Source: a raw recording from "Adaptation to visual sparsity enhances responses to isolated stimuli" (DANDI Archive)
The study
The authors image genetically targeted neurons of the motion-vision pathways in the optic lobe of living, head-fixed Drosophila while the fly views light and dark patterns. They ask how these neurons adapt to stimulus sparsity, that is, whether contrast changes are rare and isolated or dense.

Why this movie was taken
It is one of many recordings made to compare cell types of the ON (brightening) and OFF (darkening) pathways; it was not chosen for what it shows and may be uneventful. Mi1 neurons (ON-pathway medulla cells) express jGCaMP7b (R19F01 driver; brighter = more calcium) in a female 2-7 days old. One two-photon plane. Top: fluorescence, fixed contrast, gamma 0.8. Bottom: difference from each pixel's median in this clip (grey none, white brighter, black dimmer). The clip is one minute (0-59.69 s, 195 frames), starting 6.2 min into a 15 min recording; 4 raw frames are averaged per frame, at a stated 13 raw frames/s (the file also carries a conflicting rate of 3). Stimulus identity and times, and scale, are not recorded. The picture is background-subtracted and smoothed, and may be rotated or mirrored. Speckle is photon noise; paired black and white edges may be tissue motion; faint stripes may be stray stimulus light. Bleaching was not corrected.

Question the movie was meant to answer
Does Mi1 calcium change during visual stimulation, and if so when, where and in which direction?

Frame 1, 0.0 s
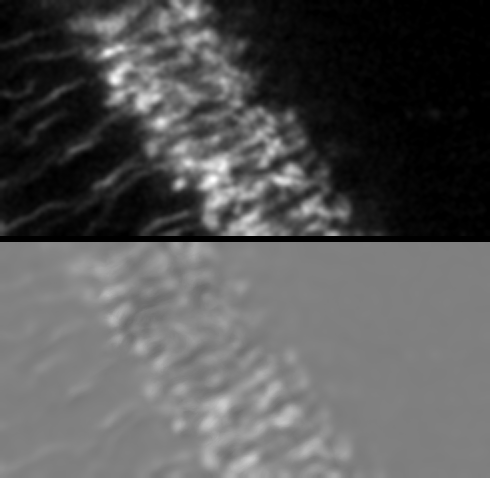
Mi1 neurons repeat once per medulla column, so each reports light from one small patch of the fly's view. From other work, lamina cells L1 (and L5) drive them: L1 hyperpolarises to brightening and releases less glutamate, which lifts an inhibitory, GluClα-mediated input, so Mi1 depolarises and its calcium rises. Mi1 arborises in medulla layers M1, M5 and M9-10, and in M10 it excites T4, the first direction-selective ON cells. The experiment asks how this gain adjusts when contrast changes are rare or dense.

Here the Mi1 arbors form the bright, clumpy band of side-by-side columns, while thin, roughly parallel neurites approach from one side, where there is less membrane and so less indicator. No neurites continue past the far edge, so the band is probably the M9-10 output layer, though it could be a more distal layer.

Many arbors, and the neurites faintly, start above their clip median, most clearly in one stretch of columns and along the neurite-facing edge. That could mean raised calcium, but adjacent dark fringes suggest a slight tissue shift, and bleaching would also make early frames brighter. One frame cannot show a visual response; matched, reversible rises would.

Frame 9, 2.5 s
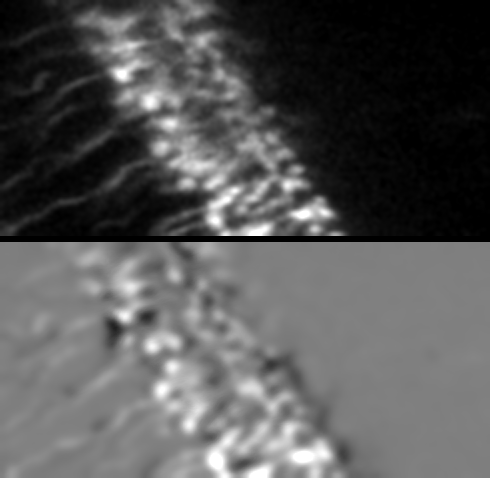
The medulla moves through the imaging plane here, so most of this change is probably the brain shifting rather than Mi1 calcium. The arbors smear at about 0.9 s, regain their starting pattern by 1.5 s, then give way by 2.5 s to a different one: the terminal band is narrower, its far edge has drawn in, and longer stretches of some neurites come into view. A calcium rise could brighten arbors but could not rearrange them or trim the layer's border. Probably the head-fixed fly moved its brain, for example by muscle contraction or proboscis movement, bringing another depth of the same columns into focus.

Many arbors along the neurite-facing side and in the lower columns now shine well above their median, beside dark patches where arbors were before. A calcium rise may be mixed in, since the gains look larger than the losses, but it cannot be separated until the tissue returns to its earlier position.

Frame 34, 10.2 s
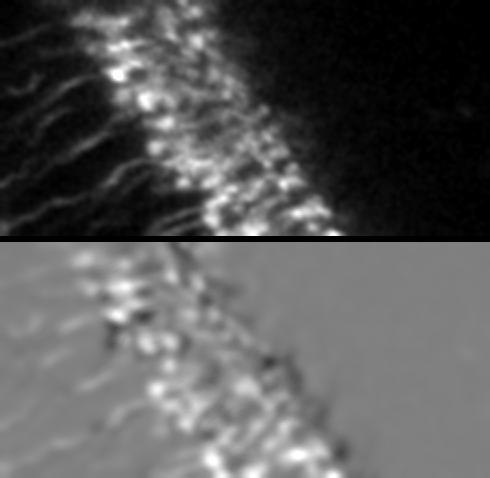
The medulla remains displaced in depth through most of this stretch, and its Mi1 arbors show no clear visual response. The terminal band stays narrow while brightness is redistributed between its faces: arbors on the neurite-facing side run roughly 20-45% above their median, while those at the far border sit somewhat below theirs, so the band as a whole is only about 10% up. A calcium rise in Mi1 should brighten both faces of the layer, so most of this pattern is probably depth, perhaps held by sustained muscle tension.

The displacement is not constant. Between about 5 and 6.2 s the gains and losses weaken together and the arbor pattern drifts back toward that of the opening frames. By 8.3-8.9 s the displaced pattern is strong again. A gradual partial return and second excursion fit a brain easing and being pulled again, better than Mi1 calcium falling and rising.

By 10.2 s the arbors have edged toward the neurites and many of their gains are weaker, yet the band still exceeds its median. Bleaching, depth or modestly raised calcium could each explain that shared remainder.

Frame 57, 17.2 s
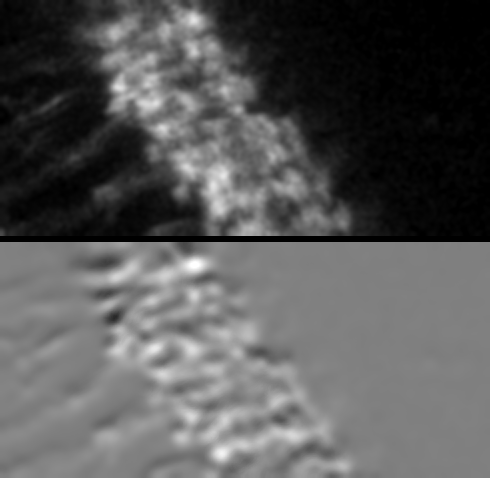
The medulla returns to its usual imaging depth between 10.5 and 11.1 s, so the displacement lasted roughly 8-9 s and then reversed instead of settling at a new depth. The terminal band widens and its far border fills out. Signal is redistributed more than lost: neurite-facing arbors fall from 20-30% above their median to about 5-12%, while far-side arbors climb from just below it to about 10% above. The difference between the two faces therefore belonged to depth.

A modest shared excess does not end with it. The band dips to about 5% above median in the smeared frames at 11.4-11.7 s, but is 15% above by 12.3 s. Mi1 calcium may be slightly raised, or this may be a brighter starting level before bleaching.

From 12.6 to 16.0 s the same columns keep their order while paired gains and losses come and go, as expected from sideways shifts, and the band's total varies only by several percent. At 17.2 s the whole array jumps along the layer and the neurites blur and dim. Displacement thus rearranges the signal without much changing its total, and no group of columns shows a rise and fall that would identify an Mi1 visual response.

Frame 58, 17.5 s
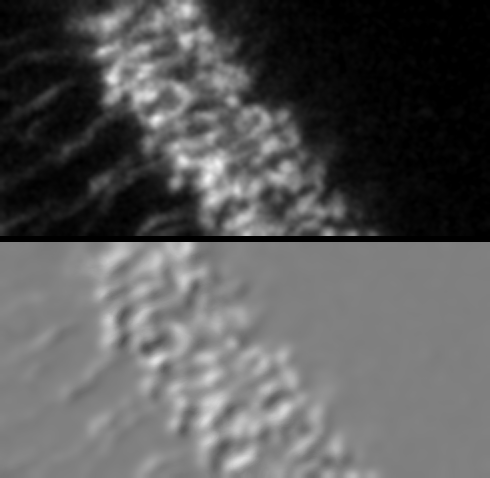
The medulla swings back past its usual position within about 0.3 s. At 17.2 s the Mi1 columns had been carried along the layer toward its lower end; by 17.5 s they lie displaced the opposite way and slightly closer to the neurites. Such an overshoot suggests a brief push on the brain followed by recoil. The arbors and neurites sharpen together, so the blur at 17.2 s probably came from tissue moving while raw frames were being averaged.

The columns keep their order and the terminal band its width. Gains and losses have re-paired to match the new position, with many arbors bright on one flank and dark on the other, so this is mostly a sideways shift, unlike the earlier change of depth. The band's total stays about 11-12% above its median before and after, so the movement redraws the pattern without a detectable change in shared Mi1 calcium.

Several arbors now resolve as rings around a dim core, probably Mi1 branches surrounding other cells' processes within a column. No visual response can be identified.

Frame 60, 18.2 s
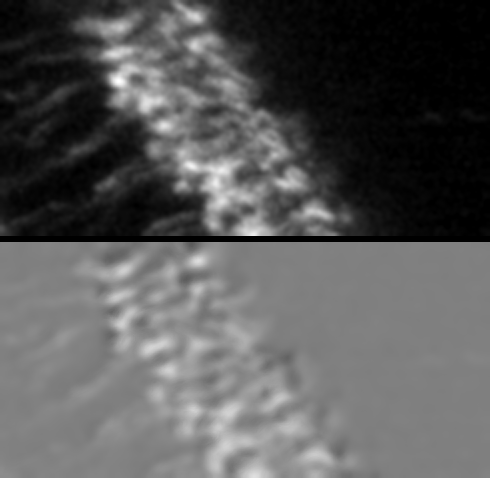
The medulla keeps moving, while the Mi1 band holds a steady shared excess. By 17.8 s the arbors pass back almost into register with their median positions and the dark fringes largely vanish. The band is then about 13% above its median, with the neurite-facing and far faces raised alike. By 18.2 s the columns have shifted slightly away from the neurites, paired gains and losses return, and the arbors look softer and streaky on the far side, yet the excess is still about 12%.

The in-register excess is therefore not a passing feature of one moment, nor mainly a change of depth: once sideways displacement is allowed for, the arbor pattern still matches the usual one closely, and both faces share the gain. Nor is it a new rise, because the band has kept much the same average since the medulla regained its depth. It could be steadily raised Mi1 calcium or indicator not yet bleached; a flat level cannot distinguish these. No visual response is established, since a response should begin and end.

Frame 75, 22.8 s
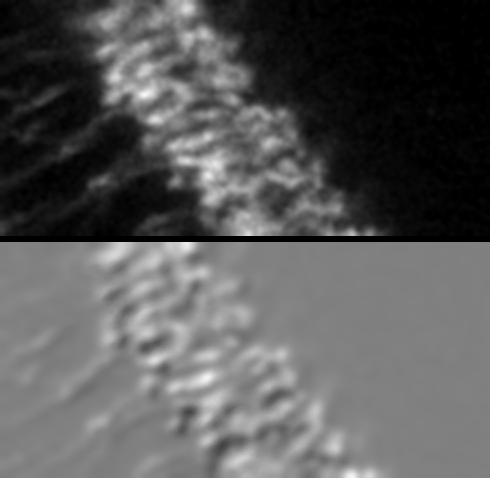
The medulla is repeatedly nudged along the layer and recoils, and the shared Mi1 signal stays high apart from two brief dips. By 19.1 s the arbors are nearly in register with their medians. A jolt smears them at 19.7 s, and by 20.3 s they are sharp but displaced the opposite way. Smaller pushes follow before register returns at 22.2 s. The largest jolt, toward the lower columns, comes at 22.5 s, and by 22.8 s the array has swung back past its usual place toward the upper columns and the neurites. A fast push with overshoot probably reflects muscle pull and elastic recoil.

The band stays about 11-18% above its median until 20.9 s whether displaced or in register, so movement alone barely changes its total. It then falls close to median at 21.5 s, with little displacement, and at 22.5 s during the big jolt, recovering within about 0.3 s each time. A brief, partial fall in Mi1 calcium could contribute to the first dip, but one averaged frame is too little to tell it from a change in excitation or light collection. Those quick recoveries rule out slow bleaching as their cause, though not as a contributor to the overall level.

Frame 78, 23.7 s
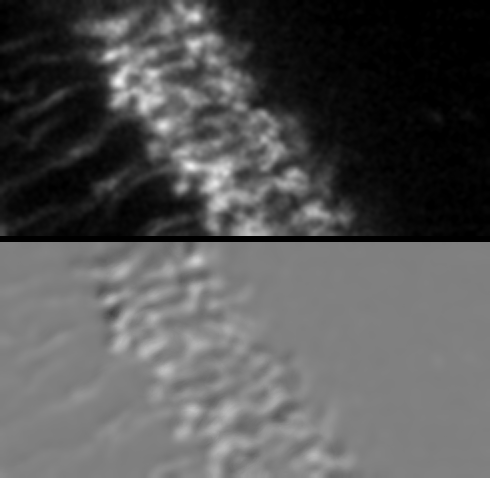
The Mi1 band begins to lose its steady excess here while the medulla slides back through its usual position. The shared signal drops from about 13% above median at 22.8 s to 4% at 23.1 s, climbs to 9% at 23.4 s, and is only about 2% above at 23.7 s. At 23.4 s the arbors are almost perfectly in register, so that level is not a displacement effect; most arbors and the neurites exceed their medians together.

The columns keep their order and the arbor pattern is preserved, so a change of depth is unlikely to account for these swings. They could be small falls and rises of Mi1 calcium shared by many columns, or small changes in how much light reaches or leaves the tissue.

By 23.7 s the pairing has reversed in the upper columns: the neurite-facing edge is dark, with bright arbors just behind it. This is mainly a smooth slide along the layer and slightly away from the neurites, probably recoil after the jolt. No column rises and falls separately from the rest.

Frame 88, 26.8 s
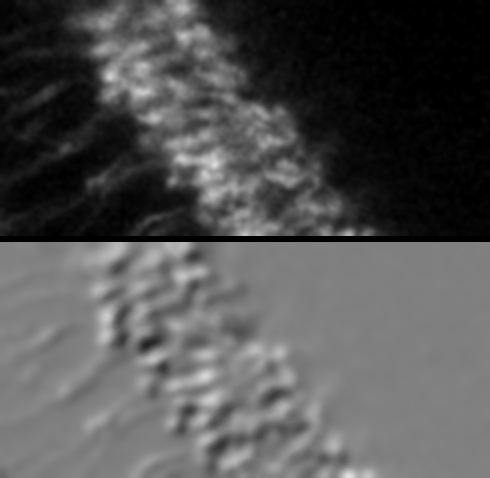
The Mi1 array shows its clearest shared dip so far, then a slower decline as movement takes over. From 24.3 to 24.6 s the band falls by about 15%, and by 24.9 s it is fully back. The arbors stay in register throughout. Upper, middle and lower columns, both faces of the layer and the neurite region all drop by nearly the same fraction, 13-16%, so neither displacement nor a change of depth explains it well.

A calcium fall shared by all columns could do this, as after a field-wide luminance change. In fly L2 neurons a related indicator, jGCaMP7f, lost half its response in about 0.28 s [PMC10060165], so a partial fall this fast is not excluded even for a slower variant. However, complete recovery in the next averaged frame, and such uniform scaling, would also fit a momentary loss of excitation or of collected light.

The shared signal then sinks from 25.2 s, reaching about 12% below median at 26.5 s as displacement grows. By 26.8 s the medulla has jumped toward the neurites and the upper columns, strongly pairing gains and losses, while the band is about 4% below its median. Without stimulus times, no visual response is established.

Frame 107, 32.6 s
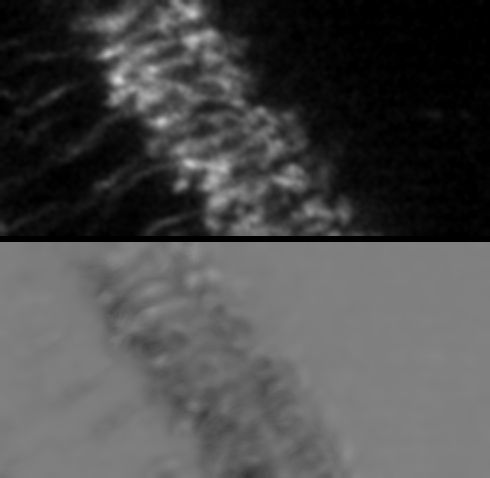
The Mi1 band now swings up and down repeatedly, by 20-30% within a second or two, and the swings can be separated from movement. The shared signal is lowest at 27.4 s, about 17% below median, and still 14% below at 27.7 s with the arbors in register. It rises to 5% above at 28.6 s and 11% above at 29.8 s, falls to 19% below at 30.8 s, returns to 5% above during the smear at 31.7 s, and falls again to 23% below at 32.6 s, most in the middle and lower columns.

Between 28.6 and 30.8 s upper, middle and lower columns drop by 18-25% and both faces of the layer dim, yet the arbor pattern is unchanged. The long depth change at 2.5-10 s did the opposite, rearranging the pattern while altering the band's total by only about 10%. Depth or sideways motion is thus an unlikely main cause.

Columns responding together to field-wide luminance would fit: brightening would raise Mi1 calcium and darkening lower it. But the neurite region dims in step with the arbors. Falling calcium throughout the cells would do that, and so would weaker excitation or collection; moving tissue in the light path can alter collected fluorescence [PMC12214772]. No stimulus times can decide it.

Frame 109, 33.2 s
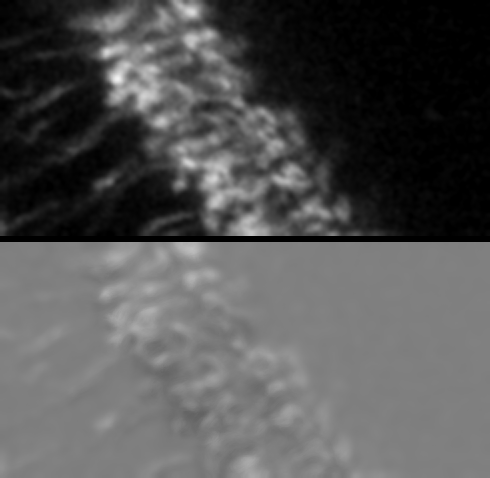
Mi1 arbors brighten together by about 30% of their low level over 0.6 s, undoing the shared deficit. The band is 23% below median at 32.6 s, 15% below at 32.9 s, and back at its median by 33.2 s. The neurites look blurred and some seem doubled at 32.9 s, so the tissue moved during the rise. But by 33.2 s the arbors are sharp and near their earlier positions, with essentially the same pattern as at the low point.

Every part of the layer takes part: upper, middle and lower columns gain 27-32%, the two faces gain 25-37%, and the neurite side brightens too. The upper columns end a few percent above their median, while the middle and lower ones, which had fallen further, end a few percent below. A depth change would be expected to rearrange arbors instead of scaling them all.

A rise this quick is plausible for jGCaMP7b if many Mi1 cells depolarise together after brightening. A shared recovery of excitation or collected light would look similar, so the fluorescence rise is secure but its origin in visually driven calcium is not.

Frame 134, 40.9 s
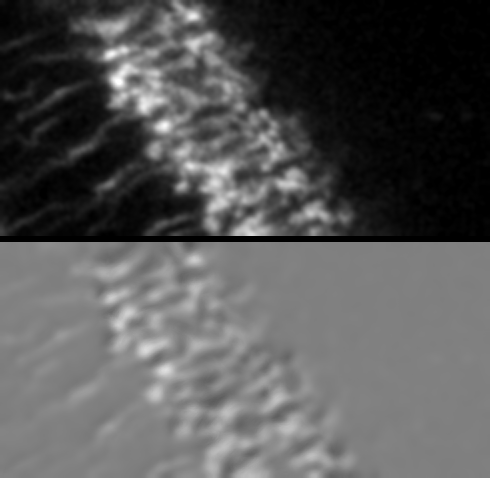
Mi1 signal makes another large shared fall and recovery, with smaller differences between columns and faces on top. After jolts along the layer at 34.2 and 35.1 s, far-border arbors stand out at 35.7 s while the neurite-facing edge of the middle columns is dim. By 38.5 s that balance reverses. Opposite changes at the two faces fit a slight tilt or depth shift better than Mi1 calcium.

The shared fall is different. The band drops from 5% above median at 36.0 s to 16% below at 36.9 s, and sinks to 22% below by 37.8 s before jumping back to 4% below at 38.2 s. At 37.8 s the arbors are nearly in register; all column groups have lost about a quarter of their signal and both faces have dimmed. Calcium falling in many columns for about a second, as after darkening, would fit, though weaker excitation or collection could too.

At 39.7 s the lower columns are 18% below median but the upper ones only 4%. The band then recovers from 15% below at 40.3 s to 6% above at 40.9 s, with the lower columns gaining more than twice as much as the upper. Because Mi1 is retinotopic, light changes reaching one part of the view could cause this, but a regional change in depth or collection could too.

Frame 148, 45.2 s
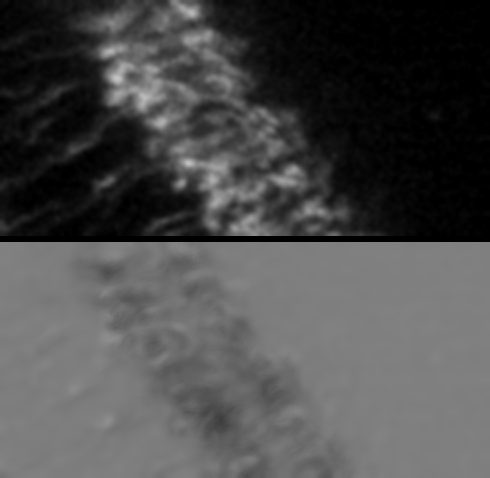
Mi1 arbors dim together by about a fifth with almost no displacement, between 44.6 and 45.2 s. The medulla is first pushed along the layer at 41.5 s and again at 43.7 s, when strong paired gains and losses appear, and recovers within about a second each time. Between pushes the band drifts down to 11% below median at 43.1 s with the arbors in register, then returns close to median. At 44.6 s the arbors are sharp and in register at about their median level. At 44.9 s they soften and are 8% below, and by 45.2 s the band is 21% below.

Upper, middle and lower columns lose 18, 20 and 24%, both faces of the layer lose similar amounts, and the arbor pattern is preserved. This argues against depth. The neurites were well above their median at 44.6 s and fall along with the arbors, so they do not exclude a drop in excitation or collected light.

Darkening would be expected to dim Mi1 this way: activating L1 experimentally inhibits Mi1 and lowers its calcium in the proximal medulla layers [PMC6079023]. A partial fall over 0.6 s is plausible for jGCaMP7b, but without stimulus times its visual origin remains a guess.

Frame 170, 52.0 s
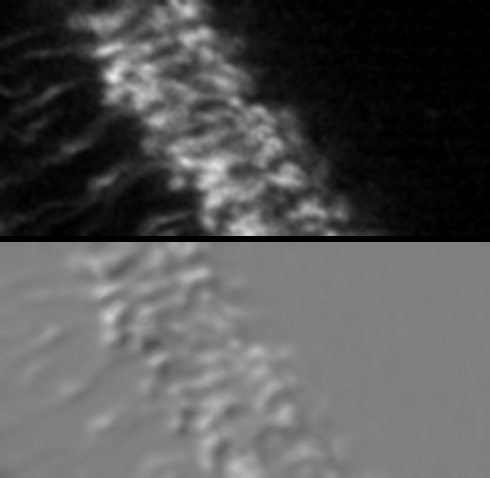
Mi1 signal falls into its longest deficit so far and then recovers abruptly. The fall at 45.2 s is interrupted by two quick returns: the band comes back to about 6% below median at 45.8 s, drops to 23% below by 46.5 s, and returns to 6% below at 47.1 s. It then sinks to roughly 25-30% below and stays low from 48.0 to 51.4 s, apart from a partial lift at 50.5 s. By 52.0 s it is back at its median, a gain of about a third in 0.6 s. So complete a recovery cannot follow bleaching.

Movement accompanies some of this, with displacement at 45.8 s and smeared arbors at 47.4 s. But at 48.6 s the columns are in register, every group is 29-34% below median, and the arbors keep their pattern. Sustained darkening that held many Mi1 cells hyperpolarised would fit, as would less excitation or collected light over those seconds.

The deficit is uneven. At 50.8 s the neurite-facing side of the lower columns has lost 37% and the far border 15-21%, with only scattered far-side arbors at median or above. One Mi1 cell's branches should largely share its calcium signal, so this difference between faces suggests a little tilt or depth change added to a deficit both faces share.

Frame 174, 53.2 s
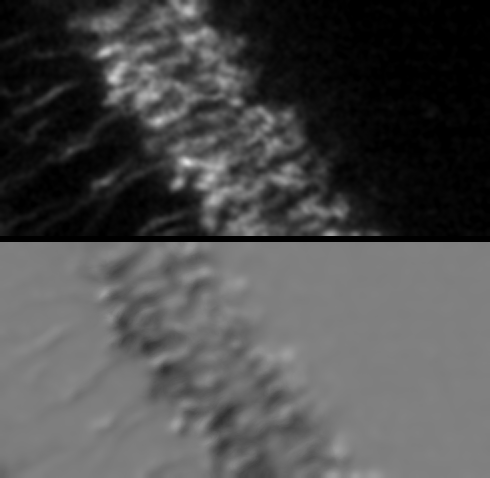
The Mi1 arbors lose about a fifth of their signal in 1.2 s, in a steady fall shared by all parts of the layer. The band goes from its median at 52.0 s to 2% below at 52.3 s, 10% at 52.6 s, 16% at 52.9 s and 21% at 53.2 s. At 52.6 s the array is shifted along the layer toward the lower columns and slightly toward the neurites, and at 52.9 s arbors and neurites blur as the tissue moves, but the decline continues smoothly through both.

At 53.2 s the arbors are crisp again and displaced only slightly. Upper, middle and lower columns have lost 18, 23 and 25%, and both faces have dimmed. The far border of the upper columns looks relatively bright because it began higher, not because it rose, so tilt or depth alone does not account for the change.

A progressive calcium fall in many Mi1 cells, as expected after darkening, fits the time course. The neurite side dims in proportion, so a shared decline in excitation or light collection remains possible, and no visual response is established.

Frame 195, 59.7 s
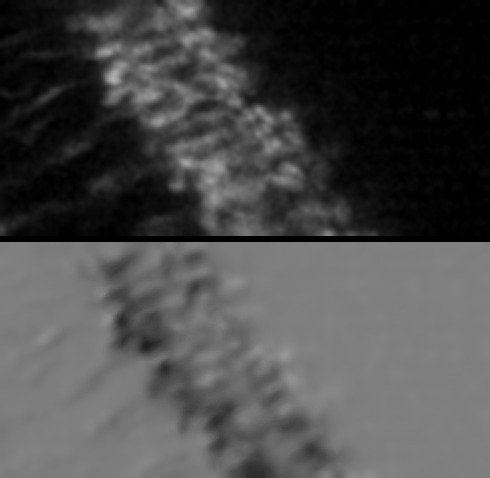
Mi1 signal stays low for most of the final stretch, with brief returns, and ends with a deeper loss in the lower columns. The band lifts to 14% below median at 54.5 s, falls back to 26% below at 55.1 s, and climbs to within 4-10% of median at 55.4-56.0 s. Movement smears and displaces the arbors, but at 56.0 s they are sharp, and their bright flanks now outweigh the dark ones. By 56.6 s the band is 24% below again. A very large jolt along the layer passes at 57.2 s, and at 57.5 s the columns are in register and 28% below.

The deepest point of the clip comes at 58.2 s, 37% below median. At 58.5 s the lower columns are down 43% but the upper ones only 25%, with both faces of the lower columns affected alike. Darkening of one part of the view could produce this in a retinotopic cell. The arbors now match their usual pattern less well, so some regional depth change may contribute.

The medulla jumps once more and smears at 59.1 s. By 59.7 s the lower columns have partly recovered, the neurites are blurred, and the neurite-facing side is lower than the far border. The clip therefore ends with a real, regionally uneven loss of Mi1 fluorescence, not tied to a stimulus.

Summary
Mi1 neurons repeat once per medulla column. From other work, brightening hyperpolarises L1, which reduces glutamatergic inhibition, with GABAergic inhibition also contributing [PMC6845231]; Mi1 then depolarises, its calcium rises and it excites T4. Here side-by-side Mi1 arbors form a dense band, probably the M9-10 output layer, with thin neurites entering from one side.

Two processes run through the minute. First, the medulla moves: it changes depth at about 2-11 s, then jolts along the layer repeatedly (17.2, 22.5, 26.8, 34.2, 41.5, 43.7, 57.2 s). Second, the shared Mi1 fluorescence changes. It averages about 10% above its median from 11 to 22 s, varying only by several percent despite the movement. From 23-24 s it swings by 20-30%, with lows near 27.4, 30.8, 32.6, 37.8, 45.2, 46.5, 48-51, 53.8 and 58.2 s and returns between them. The lows deepen, to 37% below median, whereas the highs sink much less, from 11% above at 29.8 s to 4% below at 56.0 s.

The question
Mi1 fluorescence clearly changes, in both directions, across nearly all columns; whether this is visually driven calcium the movie cannot show. Movement is not the main cause of the swings. The arbor pattern is largely preserved from high to low at 28.6 and 30.8 s, 32.6 and 33.2 s, and 44.6 and 45.2 s, while the true depth change at 2.5-10 s rearranged the pattern but altered the total by only about 10%. Bleaching cannot produce the rapid recoveries, though it may lower the baseline. Rises to brightening and falls to darkening would fit known ON-pathway signalling. Against certainty, the neurite region dims and brightens in proportion to the arbors, so shared changes in excitation or collected light are not excluded. Local differences exist, chiefly deeper losses in the lower columns at 39.7 and 58.5 s, and could be retinotopic, but regional depth changes could contribute. Stimulus times are missing and the file carries a conflicting frame rate that would stretch every interval about fourfold, so visual origin, latency and any effect of sparsity remain undetermined.

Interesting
The large shared swings begin only after about 23 s. A change of visual stimulus could explain that, as could a change in the fly's state or in the optics; my confidence in any one is low. Other Mi1 recordings in this dataset also show strong shared swings, sometimes with regional departures lasting seconds. Stimulus timestamps and a calcium-independent red marker would decide.

The medulla often jolts one way, overshoots the other way, and settles within about a second; once it stays displaced for 8-9 s. This suggests muscle pull with elastic recoil, perhaps during feeding or walking movements. I am confident of the movement but not its cause. Filming the fly would test it.

The two faces of the layer sometimes change in opposite directions (35.7 versus 38.5 s) or dim unequally (50.8 s). Tilt is most likely. Separate calcium compartments within Mi1 terminals are possible, but my confidence is low. Fast volumetric imaging of single labelled Mi1 cells would decide.

Some arbors resolve as rings around dim cores at 17.5 s. Mi1 branches may wrap other cells' processes within a column. I am moderately sure of the shape and unsure of its meaning, since neighbouring arbors could look like a ring in one plane. Sparse two-colour labelling or comparison with the medulla connectome would identify what fills the cores.

